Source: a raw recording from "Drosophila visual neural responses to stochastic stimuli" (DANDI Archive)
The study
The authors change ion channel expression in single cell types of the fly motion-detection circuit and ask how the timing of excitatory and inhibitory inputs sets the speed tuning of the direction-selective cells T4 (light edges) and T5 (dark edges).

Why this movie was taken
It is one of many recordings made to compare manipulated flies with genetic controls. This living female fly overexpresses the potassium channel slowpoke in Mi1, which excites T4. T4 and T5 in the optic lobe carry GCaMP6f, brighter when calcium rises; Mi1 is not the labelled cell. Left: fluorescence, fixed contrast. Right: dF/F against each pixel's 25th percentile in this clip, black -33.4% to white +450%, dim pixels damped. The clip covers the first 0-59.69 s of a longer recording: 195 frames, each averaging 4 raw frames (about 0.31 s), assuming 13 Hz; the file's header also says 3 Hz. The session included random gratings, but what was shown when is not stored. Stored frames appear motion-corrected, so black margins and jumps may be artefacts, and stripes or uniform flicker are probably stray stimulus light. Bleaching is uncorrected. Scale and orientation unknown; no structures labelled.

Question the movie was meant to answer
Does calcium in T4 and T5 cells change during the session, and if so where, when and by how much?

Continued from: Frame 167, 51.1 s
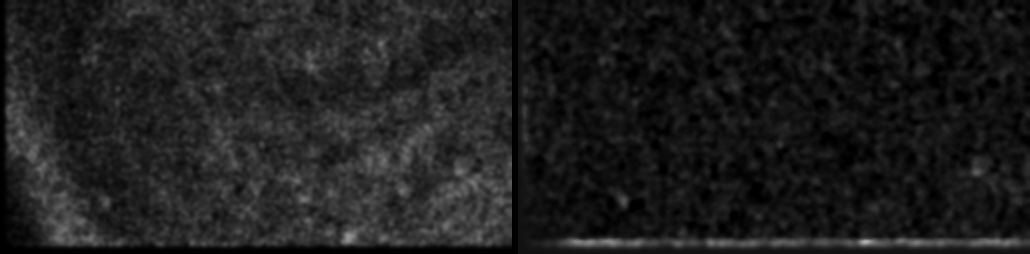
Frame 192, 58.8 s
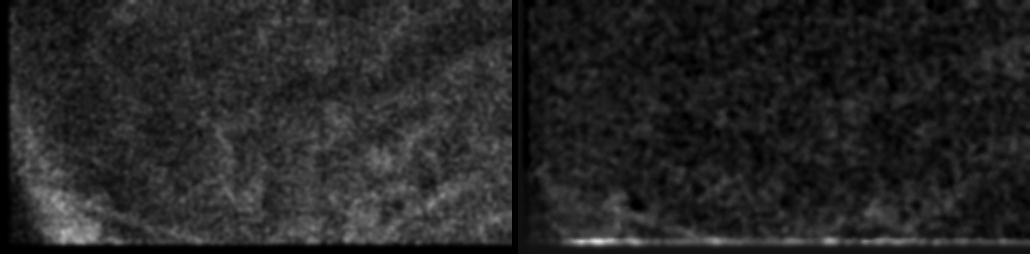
T4 and T5 neurons stay near resting calcium until about 58 s, giving no travelling response like those in the earlier bouts. One small spot in the gap beside the curved band keeps its place but wavers weakly, perhaps a neurite with slightly raised calcium or one lying at the edge of focus.

By 58.8 s the band's cut-edge end is brightening, about 40% above rest and still climbing, and fine processes emerge beside it along the cut edge. The same end and similar processes lit up at 10.5 s and 34.2 s, early in the two bouts that recruited the band. The tissue keeps its place, so sideways brain movement does not explain the change; a slight change of depth could add to it, because the resting texture alters as well. A modest calcium rise in T4 or T5 arbors is therefore the likelier reading, although it is too weak and diffuse to call a sweep. The long silence before it remains uninformative about slowpoke in Mi1.

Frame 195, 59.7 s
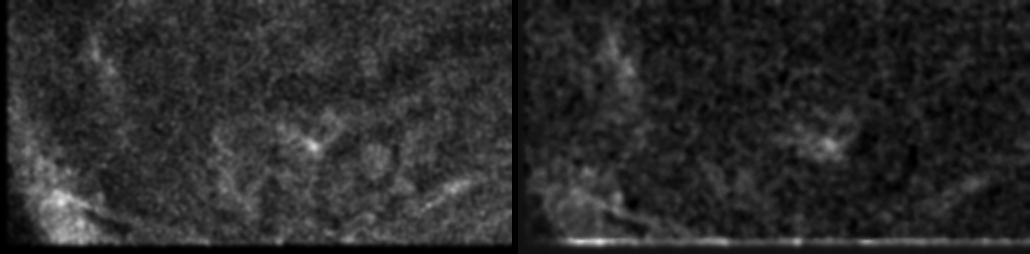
T4 or T5 neurons are probably starting a fifth calcium response as the clip ends. A small focus in the broad neuropil grows steadily from a faint patch at 59.1 s to a compact, V-shaped group of neurites at roughly 200% dF/F. From 59.4 s, a fine process in the gap beside the curved band also brightens, then extends toward the margin opposite the cut edge. The band's cut-edge end keeps climbing as well, with its fine processes still active.

The same neuropil patch, at the same place, and then the same gap process opened the first bout between 10.5 and 11.4 s. This repeat in matching order, in tissue that keeps its place, favours a real calcium response over neurites drifting into focus, and uniform stray light is rising again, as it did then. The clip ends before any stepwise advance, so I cannot call this a sweep or give its direction.

Across the minute, T4/T5 calcium rose in brief, local bouts, often to several hundred percent, with returns near rest between them. Without stimulus timing, cell identity or controls, slowpoke's effect remains unreadable.

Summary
T4 and T5 report local motion by comparing excitation and inhibition from neighbouring points in visual space. From other work, Mi1 helps excite T4 (PMC5435463), and extra slowpoke probably shortens Mi1's signal. Mi1 is unlabelled here, and T4 and T5 are not labelled separately.

The cells stayed near resting calcium until about 10.5 s. A first bout then recruited neighbouring neurites in steps away from the curved band (11.7-13.8 s), and a second followed the same direction (23.7-25.8 s). The third (33.2-35.7 s) and the weaker fourth (45.5-47.7 s) both swept toward the band, along a shared strip beside the first bout's path. A fifth was probably starting from 58.8 s. The band responded strongly only in the first and third.

Five other flies from the same dataset, three of them genetic controls, become active within about three seconds of the same times, so the bouts are probably stimulus-driven. A uniform rise in background followed the first and third bouts and ended with the second and fourth. This fits stray light from bright edges (first, third) followed by dark edges (second, fourth), though the stimulus is not stored. Locally, calcium returned near rest within about one to two seconds, probably through clearance and GCaMP6f unbinding.

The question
The movie answers this largely, apart from cell type. T4/T5 calcium clearly changes: at 0.0 s dF/F is near baseline, at 12.6 s a chain of neurites reaches over 400%, at 24.9 s neighbouring sites reach about 250%, at 35.1 s strip, band and opposite-margin neurites are active together, and at 46.8 s the strip reaches about 300%. The rise at 59.7 s, roughly 200%, is probably real but cut short.

"Where" is known relative to the band and margins; two parallel strips look like neighbouring layers but are not identified. "When" depends on the assumed 13 Hz; at 3 Hz all times stretch about fourfold. "How much" is limited by the display ceiling and by stray light, which alone adds roughly 25-30% to dF/F between some bouts. Sideways movement was very small. Slowpoke's effect cannot be judged without stimulus timing and a proper comparison with controls.

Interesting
1. The band responds when the background light rises and stays nearly silent when it falls, although the neuropil is swept both times. The band may be T4 dendrites in medulla layer 10, with T5 terminals carrying the probable dark-edge bouts. This is a well-patterned guess from four bouts. Logged bright and dark edges, or a T4-only driver, would test it.

2. The third and fourth bouts share one strip, displaced from the path of the first two and running the opposite way. In other work each lobula plate layer receives one T4/T5 subtype with one preferred direction (PMC7240302). The reversal and displacement are measured; that these are two lobula plate layers is probable. Layer reconstruction with all four directions would test it.

3. Band and neuropil are swept in matched order: the same stretch of band lights with the same stretch of neuropil in both the first and third bouts, and lines joining the pairs would not cross. From other work, T4 axons from medulla to lobula plate do not cross over in the second optic chiasm, unlike those from medulla to lobula (PMC6797552), so the pairs could be dendrites and terminals of the same T4 cells. I am moderately sure of the pairing and less sure of the cells. Tracing single labelled cells, or mapping receptive fields in both regions, would test this.

